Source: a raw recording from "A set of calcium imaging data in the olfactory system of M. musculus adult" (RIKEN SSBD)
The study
The collection holds in vivo two-photon GCaMP recordings of sensory neurons, their axon terminals in glomeruli, and mitral/tufted cells, comparing activity during nasal airflow (natural breathing, artificial sniffing or continuous flow) and during odors at several dilutions.

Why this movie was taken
It is one trial of a series pairing valeraldehyde or benzaldehyde (1:100) with periodic or continuous airflow. This one is valeraldehyde with continuous airflow; another trial has the same caption. Odor, dilution and airflow are inferred from file labels, as is the target, mitral/tufted cell dendrites in glomeruli. The odor itself may be pulsed. GCaMP variant not recorded. Both panels show the same 509 x 24 µm strip, 0.66 µm per pixel. Top, gray: fluorescence, lightly smoothed. Bottom: dF/F against the mean of 47-52 s, 4 µm blur: black no change, red +30%, yellow +80%, white +150% or more, blue -25%, cyan -50%. 207 frames, each the mean of 3 scans, 0.106 s apart, covering 47.0-68.8 s of a 76 s recording. Stimulus times are not recorded; onset near 54 s is inferred from other trials in the series. No motion or bleaching correction; detector offset not subtracted. The trial was not selected and may be uneventful.

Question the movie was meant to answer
Does fluorescence along the strip change around the inferred odor time under continuous airflow, and if so where, when and in which direction?

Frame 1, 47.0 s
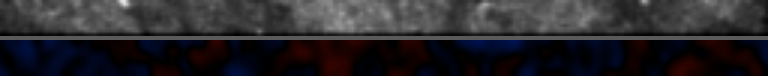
The strip probably crosses several glomeruli at the surface of the olfactory bulb, where mitral and tufted cells spread the apical dendrites that carry GCaMP. In the mouse, sensory neurons expressing the same odorant receptor send their axons to shared glomeruli and release glutamate there. This excites the tufts directly and through external tufted cells, while periglomerular and short-axon cells inhibit them. Calcium enters the tufts through voltage-gated channels and NMDA receptors, so GCaMP reports dendritic depolarization and spiking, smoothed over hundreds of milliseconds.

Sniffing normally delivers odor in pulses, and sensory neurons also respond to the mechanical force of airflow. Continuous flow removes that rhythm, so this trial asks whether valeraldehyde still raises or suppresses dendritic calcium, and in which glomeruli.

For now the dendrites appear to be at rest. Resting GCaMP lights broad patches of neuropil, roughly glomerulus-sized, with dimmer gaps that probably hold periglomerular cell bodies, vessels or unlabelled tissue. Calcium lies close to the baseline mean: slight rises and dips are intermixed along the strip, and no whole patch stands out strongly. These could be spontaneous activity, but photon noise or slight tissue movement would look similar in a single frame.

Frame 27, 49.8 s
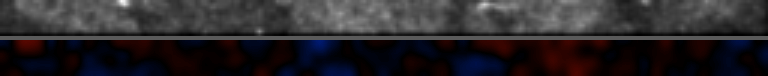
The dendrites are still at baseline, but two glomerulus-sized patches fluctuate as wholes. The broad bright one beside the short bright process swings most: it rises about 7% at 47.4 s, sags to about -6% around 48.8-49.0 s, jumps to +9% at 49.2 s and is still mildly raised at 49.5-49.8 s. The central patch rises about 4-6% around 47.3-47.7 s and dips about 4% at 49.5 s, mostly at other moments. The far patch barely moves.

Because each swing is shared across a whole patch and exceeds the 1% jitter of the far patch, photon noise alone is an unlikely cause. One guess is spontaneous activity. In other bulb studies, external tufted cells burst on their own, and gap junctions and shared glutamate synchronize tufts of the same glomerulus. The dips may then be pauses in that ongoing activity, since the reference mean includes it, and need not mean active inhibition. Slight axial tissue movement could look similar. Either way, an odor response here must outlast or exceed these swings.

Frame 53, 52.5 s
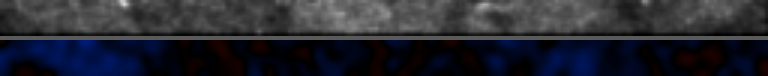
The dendrites are still in their spontaneous, pre-odor state, with coherent swings in several putative glomeruli. The patch beside the short bright process falls about 5% below its mean at 50.7 s, rises by about 5% at 51.6 s and is down 4-7% around 51.9-52.2 s. The central patch dips about 5% at 50.2 s, then rises 6-7% across its width at 51.3-51.4 s, the clearest event of this interval. The end patch bordered by a bright spot dips by about 6% at 51.9 s and again at 52.5 s, with a return to slightly above its mean in between.

The patches swing independently of one another, which argues against a change in laser power or a single bulb-wide input. Tufts within each glomerulus may be waxing and waning together, through shared excitation and local inhibition, but small local tissue movement remains possible. No regular sniff-like rhythm is apparent, as expected if continuous flow has removed the sniff. The newest dip precedes the inferred odor time and rests on one frame, so it cannot be called suppression.

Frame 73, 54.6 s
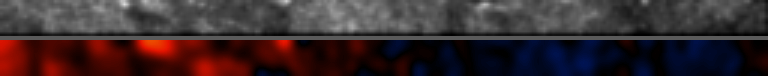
Dendrites in part of the strip probably begin responding to valeraldehyde. Calcium is flat through 54.5 s, then within a single frame, by 54.6 s, the end patch bordered by the bright spot and the dimmer tissue between it and the central patch both rise by about 10%. The central patch rises only about 2%, on its near side. Local peaks of roughly +20-37% exceed every earlier swing, and the timing fits the inferred onset. Fast glutamate release onto tufts, then spiking and calcium entry, could produce this step without a sniff rhythm.

The patch beside the short bright process is about 5% below its mean and the far patch about 3% below. The former had dipped by 9% at 52.8 s without odor, so lateral inhibition is not shown. The end patch's earlier dips at 52.5 and 53.2 s had reversed by 53.6 s, so they were not lasting suppression.

The strongest rises lie in the patch's outer edge and in patches of the dim tissue, where fine processes brighten; these may be the dendrites that receive drive first. Persistence would favour an odor response over local movement.

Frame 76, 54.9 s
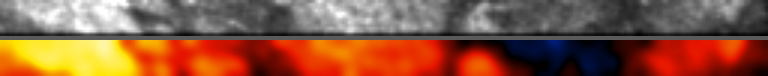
Valeraldehyde is now probably driving several glomeruli, each with its own delay and strength. Tufts in the end patch respond first: calcium surges across nearly the whole patch by 54.7 s, roughly doubles by 54.8 s, then levels off. The central and far patches follow about 0.2 s behind: at 54.8 s they have reached about +18% and +12%, and at 54.9 s about +40% and +26%. Such a rise, filling patches whose structures stay in place, makes tissue movement a poor explanation.

Different receptor sensitivities could produce this order, because weakly driven sensory neurons reach threshold later as odor builds up. External tufted cells may then amplify each glomerulus's input into a step. The plateau is too short to show steady drive.

Beside the short bright process a small area rises to about +37%, but most of the adjoining patch stays below its mean, by about 7% at 54.7-54.8 s. It may lack matching receptors, respond later or receive brief inhibition; the repeat of this trial shows a similar dip at onset, but the depth is within the patch's earlier range.

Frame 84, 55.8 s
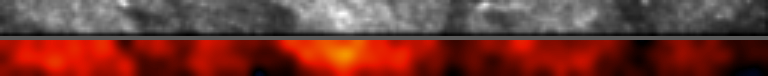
Dendritic calcium stays raised in the putative odor-responsive glomeruli, but it now rises and falls. The end patch drops from about +94% at 54.9 s to +30% by 55.2 s, returns to about +109% at 55.5 s and is near +28% at 55.8 s. The central patch swings less, between about +54% and +32%, and peaks roughly 0.1-0.2 s later. The far patch sinks from about +29% toward +12%.

Pulsed delivery of the odor is the likeliest pacemaker. The two peaks are about 0.6 s apart, the interval of the artificial sniffs elsewhere in this series, and the repeat trial cycles in the same way from onset. External tufted bursting could sharpen each pulse. Breathing movement fits poorly, because tissue outlines hold their place and the patches peak at different times; each fall spans about three frames, a rate that a fast GCaMP could follow.

Beside the short bright process, the small area brightens with the end patch. The adjoining patch does the reverse: about +6% at 55.2 s, back to baseline at 55.5 s and +20% at 55.8 s. It is probably responding about 0.3 s late, or recovering from brief inhibition after each pulse.

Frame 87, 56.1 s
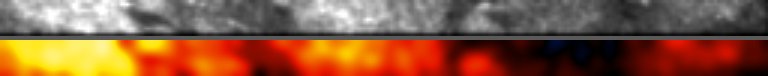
Dendrites in the end patch are driven again, probably by another pulse of valeraldehyde: from about +28% at 55.8 s their calcium passes +70% by 55.9 s and levels off near +95-98% at 56.0-56.1 s. This is the third high phase, roughly 0.5-0.6 s after the second. Odor reaching the epithelium in puffs would give sensory terminals a burst of glutamate release per puff even under steady air. External tufted cells could add to each burst, but need not set its timing. The dark gap beside the patch stands out because dendrites on both sides of it fill with calcium while it stays in place.

The central patch follows differently, easing to about +27% before climbing to +46% at 56.1 s; that lag suggests slower sensory input or later recruitment of its tufts. The far patch recovers only to about +18%.

Beside the short bright process, the adjoining patch falls back almost to baseline as the small area brightens again to about +27%. The two belong to differently timed sets of dendrites, and the adjoining patch's next rise would distinguish a delayed response from a passing fluctuation. So shallow a dip does not show inhibition.

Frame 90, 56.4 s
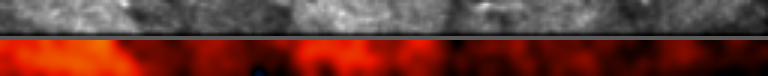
Dendrites in the end patch leave their third high phase but stay above rest: calcium falls from about +95% to +31% between 56.1 and 56.3 s, then edges up to about +41%. If pulsed odor paces this patch, tufts are pausing between bouts of glutamate drive while calcium is cleared and GCaMP decays. The signal roughly halves per frame in mid-fall, as it did after the two earlier surges.

The central patch again follows late, holding about +46% through 56.2 s before easing toward +25%. This repeated lag favours glomerulus-specific timing, from slower sensory input or from later recruitment of external tufted cells. The far patch drifts down to about +8%, so its share of the response is shrinking.

Beside the short bright process, the small area loses its rise as the adjoining patch climbs from near baseline to about +11-13%. This opposite swing now repeats for the third time, while the bright process brightens along with the patch, as if both belonged to one glomerulus whose drive arrives about 0.3 s after that of the end patch. Cyclic inhibition followed by release could produce the same phase, and this record cannot separate them.

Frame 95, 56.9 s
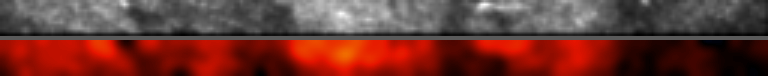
Tufts in the end patch go through a fourth high phase, about 0.6 s after the third, so a regular rhythm now rides on the probable valeraldehyde response. Calcium passes +80% at 56.5 s, reaches about +99% at 56.6 s and drops to about +23% by 56.9 s. No such rhythm was present before the odor, when breathing would have moved the tissue just as much, so pulsed odor is the better explanation; external tufted bursting could reinforce it.

The central patch sinks to about +22-26% at 56.5-56.6 s, then climbs to about +34% at 56.7 s as the end patch falls. It peaks one frame after the end patch and about two frames before the patch beside the short bright process, so the three glomeruli keep separate timings that one shared movement would not give.

That adjoining patch goes from baseline to about +22%, its largest rise yet, together with the bright process beside it. A delayed odor response is the simplest reading, since each rise follows a high phase of the end patch by about 0.3 s. The far patch fades to about +5%.

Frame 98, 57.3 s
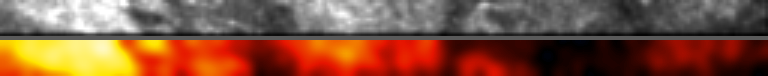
Dendrites in the end patch enter a fifth high phase about 0.6 s after the fourth, and the probable valeraldehyde drive still recruits them almost fully. Calcium climbs from about +23% at 56.9 s to +47% at 57.1 s and reaches about +98% at 57.3 s, close to the two previous peaks though below the second, near +109%. Before the odor this patch swung by only a few percent and without this rhythm. Each puff of odor probably delivers a new volley of sensory input, which external tufted cells may amplify.

The central patch sags to about +27%, then returns to about +34% by 57.3 s, lower than in its first cycles but still well above rest. The far patch recovers weakly to about +14%.

Beside the short bright process, the adjoining patch loses its whole +22% rise and reaches baseline as the end patch surges. Its response is therefore phasic: tufts there are driven, or released from inhibition, late in each cycle and are quiet again when the next pulse arrives. Dips that only reach baseline do not establish inhibition.

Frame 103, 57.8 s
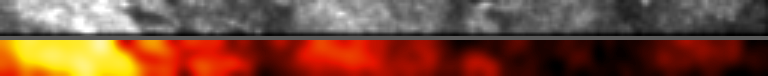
Dendrites in the end patch complete a fall and a sixth surge about 0.5-0.6 s after the fifth, so the probable valeraldehyde response persists. Calcium drops from about +98% to +22% by 57.6 s, then reaches about +93% by 57.8 s. In the same frame as that trough, the patch beside the short bright process peaks near +18% and the far patch is almost at baseline; all three then reverse together. Tufts in these glomeruli thus share a clock but not a phase. A common odor pulse, reaching them with different delays and through different circuits, would do this; the outlines of the patches do not shift between peak and trough, so movement through focus is a weak alternative.

Tufts in the central patch behave differently: calcium peaks near +42% at 57.4 s, one frame after the end patch, falls to about +21% at 57.7 s and has only begun to recover by 57.8 s. Its usual lag could explain this. Weakening drive or adaptation is possible too, because its latest peak is below the +54% it reached early on.

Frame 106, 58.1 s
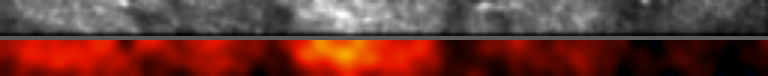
Tufts in the central patch still respond, probably to valeraldehyde: their calcium climbs from about +26% to +36% between 57.8 and 58.0 s and holds there at 58.1 s. The rise begins by 57.9 s, while the end patch is still near +86% and the patch beside the short bright process is at baseline, and it continues as both reverse. That timing points to glomerulus-specific activity, through slower sensory input or later recruitment of external tufted cells. The peak is nevertheless lower than the +42% of the last cycle and the +54% of the second, so the drive to this glomerulus may be slowly weakening.

Dendrites in the end patch leave their sixth high phase, falling from about +86% to +27% in two frames, as they did after earlier surges. The patch beside the short bright process returns to about +13% as the far patch fades to about +3%. Its rise again comes late in the cycle, which fits a delayed response; the preceding dip to baseline reverses too quickly to show sustained inhibition.

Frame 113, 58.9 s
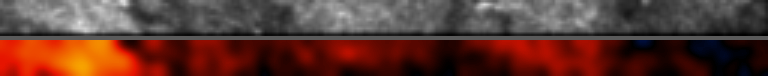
Tufts in the central patch are losing some of their probable valeraldehyde drive. Their calcium slides from about +35% to +24% by 58.3 s, recovers only to about +33% at 58.5 s as the end patch falls, then sinks to about +11% at 58.9 s, the lowest since they joined the response. Their peaks have now shrunk from about +54% to +33%. Receptor adaptation or presynaptic inhibition of sensory terminals could cause this; adaptation over repeated odor sampling, differing between glomeruli, has been seen in glutamate signals onto these dendrites (PMC8059884). The newest trough alone rests on one frame.

Dendrites in the end patch still respond. They pass a seventh high phase of about +94% at 58.4 s, fall to about +21% by 58.7 s and climb again to about +47%. This argues against odor drive having ended everywhere.

The patch beside the short bright process again peaks near +19% in the end patch's trough, at 58.7 s, keeping its delay of about 0.3 s, and the far patch is almost back at baseline. Lateral inhibition remains unproven.

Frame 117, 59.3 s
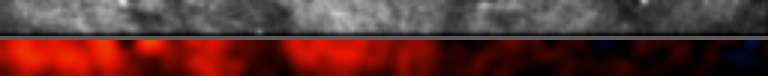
Tufts in the central patch are still being driven, probably by valeraldehyde: their calcium recovers from about +11% at 58.9 s to +30% at 59.1-59.2 s and eases to about +19% at 59.3 s. The low point at 58.9 s was therefore a trough between pulses, but this peak is again a little lower than the one before it, so adaptation or gradually falling drive remains likely.

Dendrites in the end patch reach an eighth high phase about 0.6 s after the seventh, at about +89% on average at 59.1 s, and fall to about +30% two frames later. The dim tissue between the two patches also rises, to about +32%, and keeps about +18% at 59.3 s. The central patch holds its peak a frame longer than the end patch, compatible with slower recruitment.

The patch beside the short bright process falls from about +18% to baseline at 59.2 s and has barely risen by 59.3 s. It was quiet while the end patch peaked, as in earlier cycles, which fits drive arriving late in each cycle better than sustained inhibition. The far patch rises only to about +7% and returns to rest.

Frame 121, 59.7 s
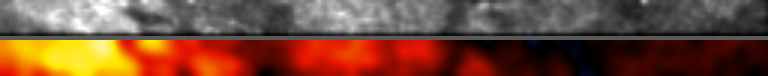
Tufts in the end patch are driven into a ninth high phase about 0.5-0.6 s after the eighth, so the probable valeraldehyde response persists, though slightly weaker. Calcium bottoms near +19% at 59.4 s, reaches about +60% by 59.5 s and +87% at 59.6 s. Successive peaks have slipped from about +109% to this level, a mild decline beside the near-halving in the central patch. Sensory adaptation could produce both, with each glomerulus losing drive at its own rate.

Recruitment is staggered. While the end patch is already climbing at 59.5 s, the central patch is still sinking to about +12%, and the dim tissue between them stays near +13%. Both then rise by 59.6 s, to about +27% in the central patch and +29% in the dim tissue by 59.7 s. Slower sensory input or later external tufted recruitment could produce this lag.

The patch beside the short bright process reaches only about +6% around this trough, its weakest late-phase rise for several cycles. Delayed drive there evidently varies from pulse to pulse. The dip that accompanies the surge is too small to show inhibition. The far patch stays near rest.

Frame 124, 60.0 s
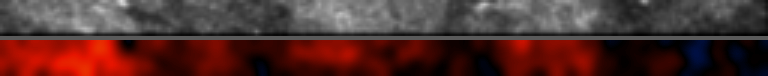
Tufts in the end patch leave their ninth high phase but stay above rest, so valeraldehyde is probably still driving them. Calcium steps down from about +82% at 59.7 s to +48% and then +25% by 59.9 s, where it levels off, slightly higher than the last trough. The fall spans about three frames, like those of earlier cycles, and fits calcium clearance and GCaMP decay in a pause between odor pulses.

The central patch again follows late. It peaks near +30% at 59.8 s as the end patch falls, is still near +24% at 59.9 s, then drops to about +11%. Later recruitment or slower sensory input would give that order, and once its drive stops this glomerulus clears its calcium as fast as the end patch does.

The patch beside the short bright process climbs from baseline to about +13%, restoring the late-phase rise that was weak in the last trough. A response delayed by about 0.3 s remains the simplest reading. The far patch returns to its mean, dipping slightly below in places, too little to show inhibition.

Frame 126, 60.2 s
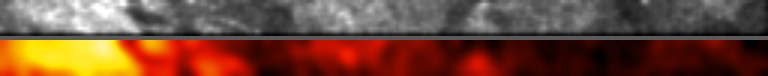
Tufts in the end patch are driven into a tenth high phase, about 0.6 s after the ninth, so the probable valeraldehyde response persists almost six seconds after it began. Calcium leaps from about +27% to +65% in one frame, then reaches about +85% by 60.2 s, a little below all earlier peaks.

The dim tissue rises with it, to about +15% at 60.1 s and +25% at 60.2 s, and thin strands that crossed it at earlier peaks brighten again in the same places. They are probably fine dendrites driven by the same pulse. The central patch is still near +9% at 60.1 s and recovers only to about +18%, keeping its lag.

The patch beside the short bright process falls from about +13% to +5% while the small area there brightens to about +21%, so two sets of dendrites within a few tens of micrometres remain in opposite phase. Their different delays suggest separate glomeruli, or separate parts of one, with different input. The far patch rises to about +8%, so its brief dip was not lasting suppression.

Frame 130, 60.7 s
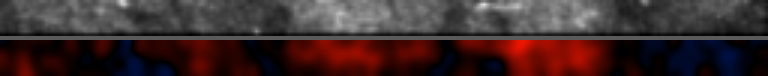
Tufts in the end patch lose almost all of their calcium signal, so valeraldehyde drive may be ending or failing to sustain a new burst. Calcium falls from about +85% at 60.2 s to +69%, +38% and +17%, and is near +3% by 60.7 s, the deepest trough since the response began. The fall is as quick as in earlier cycles, but it now continues to baseline instead of being caught by the next surge. Odor offset is the simplest cause; receptor adaptation or presynaptic inhibition would more likely fade over several pulses.

The central patch again follows late, peaking near +31% at 60.4 s before sinking to about +11%, and the dim tissue also returns nearly to rest.

The patch beside the short bright process climbs to about +17-19% with the bright process, as it does after each high phase, so its late drive follows the tenth pulse too. The far patch dips about 3% below its mean, too little to show inhibition. Only a missing next surge would establish that drive has stopped.

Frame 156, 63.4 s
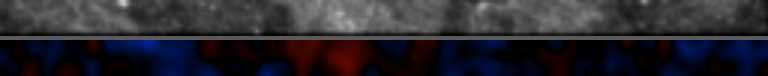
Valeraldehyde drive has probably ended, because tufts in the end patch make no new surge. Their calcium dips to about -5% at 60.8-61.0 s and then stays within about 3% of baseline through 63.4 s, long enough for several missed cycles. The 0.6 s rhythm stops with the response in every patch, as pulsed odor predicts and as a continuing breathing movement would not.

The central patch does not simply decay. It is back within 1-5% of baseline at 60.8-60.9 s, then produces small separate transients of about +12-13% near 61.1, 61.7 and 62.7 s and is near +4% at 63.4 s. Spontaneous bursts in a still excitable glomerulus fit this better than slow GCaMP decay. Beside the short bright process, the rise holds at about +10-17% until 61.2 s, fades unevenly and reaches baseline by 62.3 s; the repeat trial shows a similar tail, so this late drive is probably odor-related.

The far patch, the dim tissue nearest the end patch and the small area settle about 4-6% below their means, and do so in the repeat trial too. Post-odor inhibition or reduced sensory release is possible. Bleaching fits poorly because neighbouring patches are spared, but vascular change or slow focus drift could contribute.

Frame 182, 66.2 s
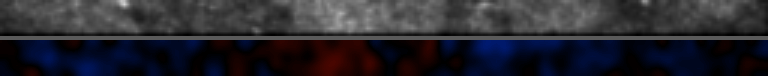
Dendrites along the strip have returned to small, spontaneous-like fluctuations, and no new surge appears in the end patch. Its calcium is mixed around the mean, with one brief rise to about +6% at 63.9 s, and mostly 2-5% low after 64.4 s, so the probable valeraldehyde drive still appears to be over.

The central patch's transients have stopped by 63.5 s. It stays near its mean and rises only to about +3-5% at 65.0 and 65.8-66.2 s, no more than it did before odor, so these are probably spontaneous.

The patch beside the short bright process sits about 6% low at 63.6-63.9 s, rises by about 6% at 64.3 and 65.7 s and is slightly low again at 66.2 s, much as it fluctuated before odor.

The dim tissue nearest the end patch and the far patch remain low, but their dips shrink, from about 8% to 4% and from about 5% to 2%. Bleaching would not reverse. Fading post-odor inhibition or recovering sensory release would, although slow focus drift could look alike. The dips are too shallow to establish inhibition.

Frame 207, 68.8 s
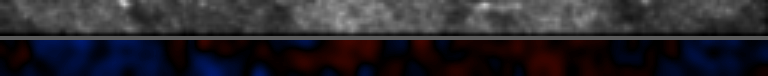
The strip ends without another odor-like surge: tufts in the previously driven glomeruli stay near rest, so the valeraldehyde response ended around 60.7 s, apart from late activity in the central patch and in the patch beside the short bright process. The central patch rises to about +6% at 66.3 s, is about 3% low at 66.6 s and again near 68.2 s, and ends near +2%. The patch beside the short bright process drifts around its mean, about 7% low at 68.2 s and +3% at 68.8 s. Both stay within pre-odor swings, as expected from spontaneous tuft activity, small focus shifts, or both.

The end patch, the most strongly driven glomerulus, sits about 3% low on average. This shift appears late, after several seconds close to the mean, and is not seen in the repeat trial, so it looks more like local bleaching or slow drift than lingering inhibition. The far patch, deeper just after the response, has recovered to about 2% below its mean. A dip that begins with odor offset and then fades is what post-odor inhibition or reduced sensory release would give, but at this size it cannot establish suppression.

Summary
Sensory axons release glutamate onto mitral/tufted cell tufts in glomeruli. External tufted cells can amplify that input, local interneurons restrain it, and dendritic GCaMP reports the resulting calcium. From 47.0 to 54.5 s, the putative glomeruli showed only independent fluctuations of up to about 9%, with no sniff rhythm. Calcium then rose in the end patch by 54.6 s and roughly doubled by 54.8 s, while the central patch and, more weakly, the far patch joined at 54.8-54.9 s. Valeraldehyde is the probable cause.

The end patch passed through ten high phases 0.6 s apart, its peaks slipping from about +109% to +85% with troughs of +20-30%. The central patch usually peaked about 0.1-0.2 s later and weakened more, from about +54% to +31%; the far patch faded from +29% to under +10%. The patch beside the short bright process dipped about 7% at onset, then usually rose about 0.3 s after the end patch's peaks, to about +10-22%. The end patch was near baseline by 60.7 s and did not surge again. The central patch made small separate transients until about 63 s, and the patch beside the process stayed raised until about 62 s. Pulsed odor best explains the rhythm.

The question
Yes: fluorescence increases near the inferred odor time, in the end patch by 54.6 s, then centrally and weakly in the far patch by 54.8-54.9 s. The frames at 55.8 and 57.8 s show that it is strong but cyclic, against the mixed baseline at 47.0 s. It persists at 60.0 s, collapses by 60.7 s and is absent at 68.8 s. The patch beside the short bright process also increases, weakly and late in most cycles, and the repeat trial shows the same phase and tail. Its dip at onset recurs there but lies within its pre-odor range. After the response the far patch and neighbouring dim tissue sit about 5% low and partly recover; the repeat trial agrees, so mild post-odor suppression is possible but not established. Before odor, the matching periodic-airflow trial shows a 0.6 s rhythm that is missing here, as continuous flow should ensure. Without recorded stimulus times or a continuous-air blank, valeraldehyde remains the probable rather than the proven cause.

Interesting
1. The end patch cycles at about 1.7 Hz despite continuous airflow. Pulsed odor probably paces it, with moderate to high confidence: the rhythm starts and stops with the response, has the same 0.6 s interval in the other trials, and comes without matching displacement of the tissue. External tufted bursting could sharpen it. Record odor concentration and respiration alongside the dendrites, then deliver the odor without pulses.

2. Neighbouring patches share the rhythm but not its phase: the central patch lags slightly, and the patch beside the short bright process runs nearly opposite. The lags are reproducible, but their cause is uncertain. Slower sensory input, later tufted recruitment, or inhibition followed by release could each produce them. Inhalation-linked glutamate input does differ in latency between glomeruli (PMC8059884). Imaging glutamate and calcium together, then blocking GABA receptors, would separate these.

3. Responses weaken at different rates, little in the end patch and strongly in the central and far patches. The decline is clear and larger than the few percent of later baseline change. Receptor adaptation is a reasonable guess, since habituation of these responses after prolonged odor reflects reduced peripheral input in other work (PMC4585128); presynaptic inhibition is an alternative. Compare sensory terminals with tufts over longer odor trains and several dilutions.

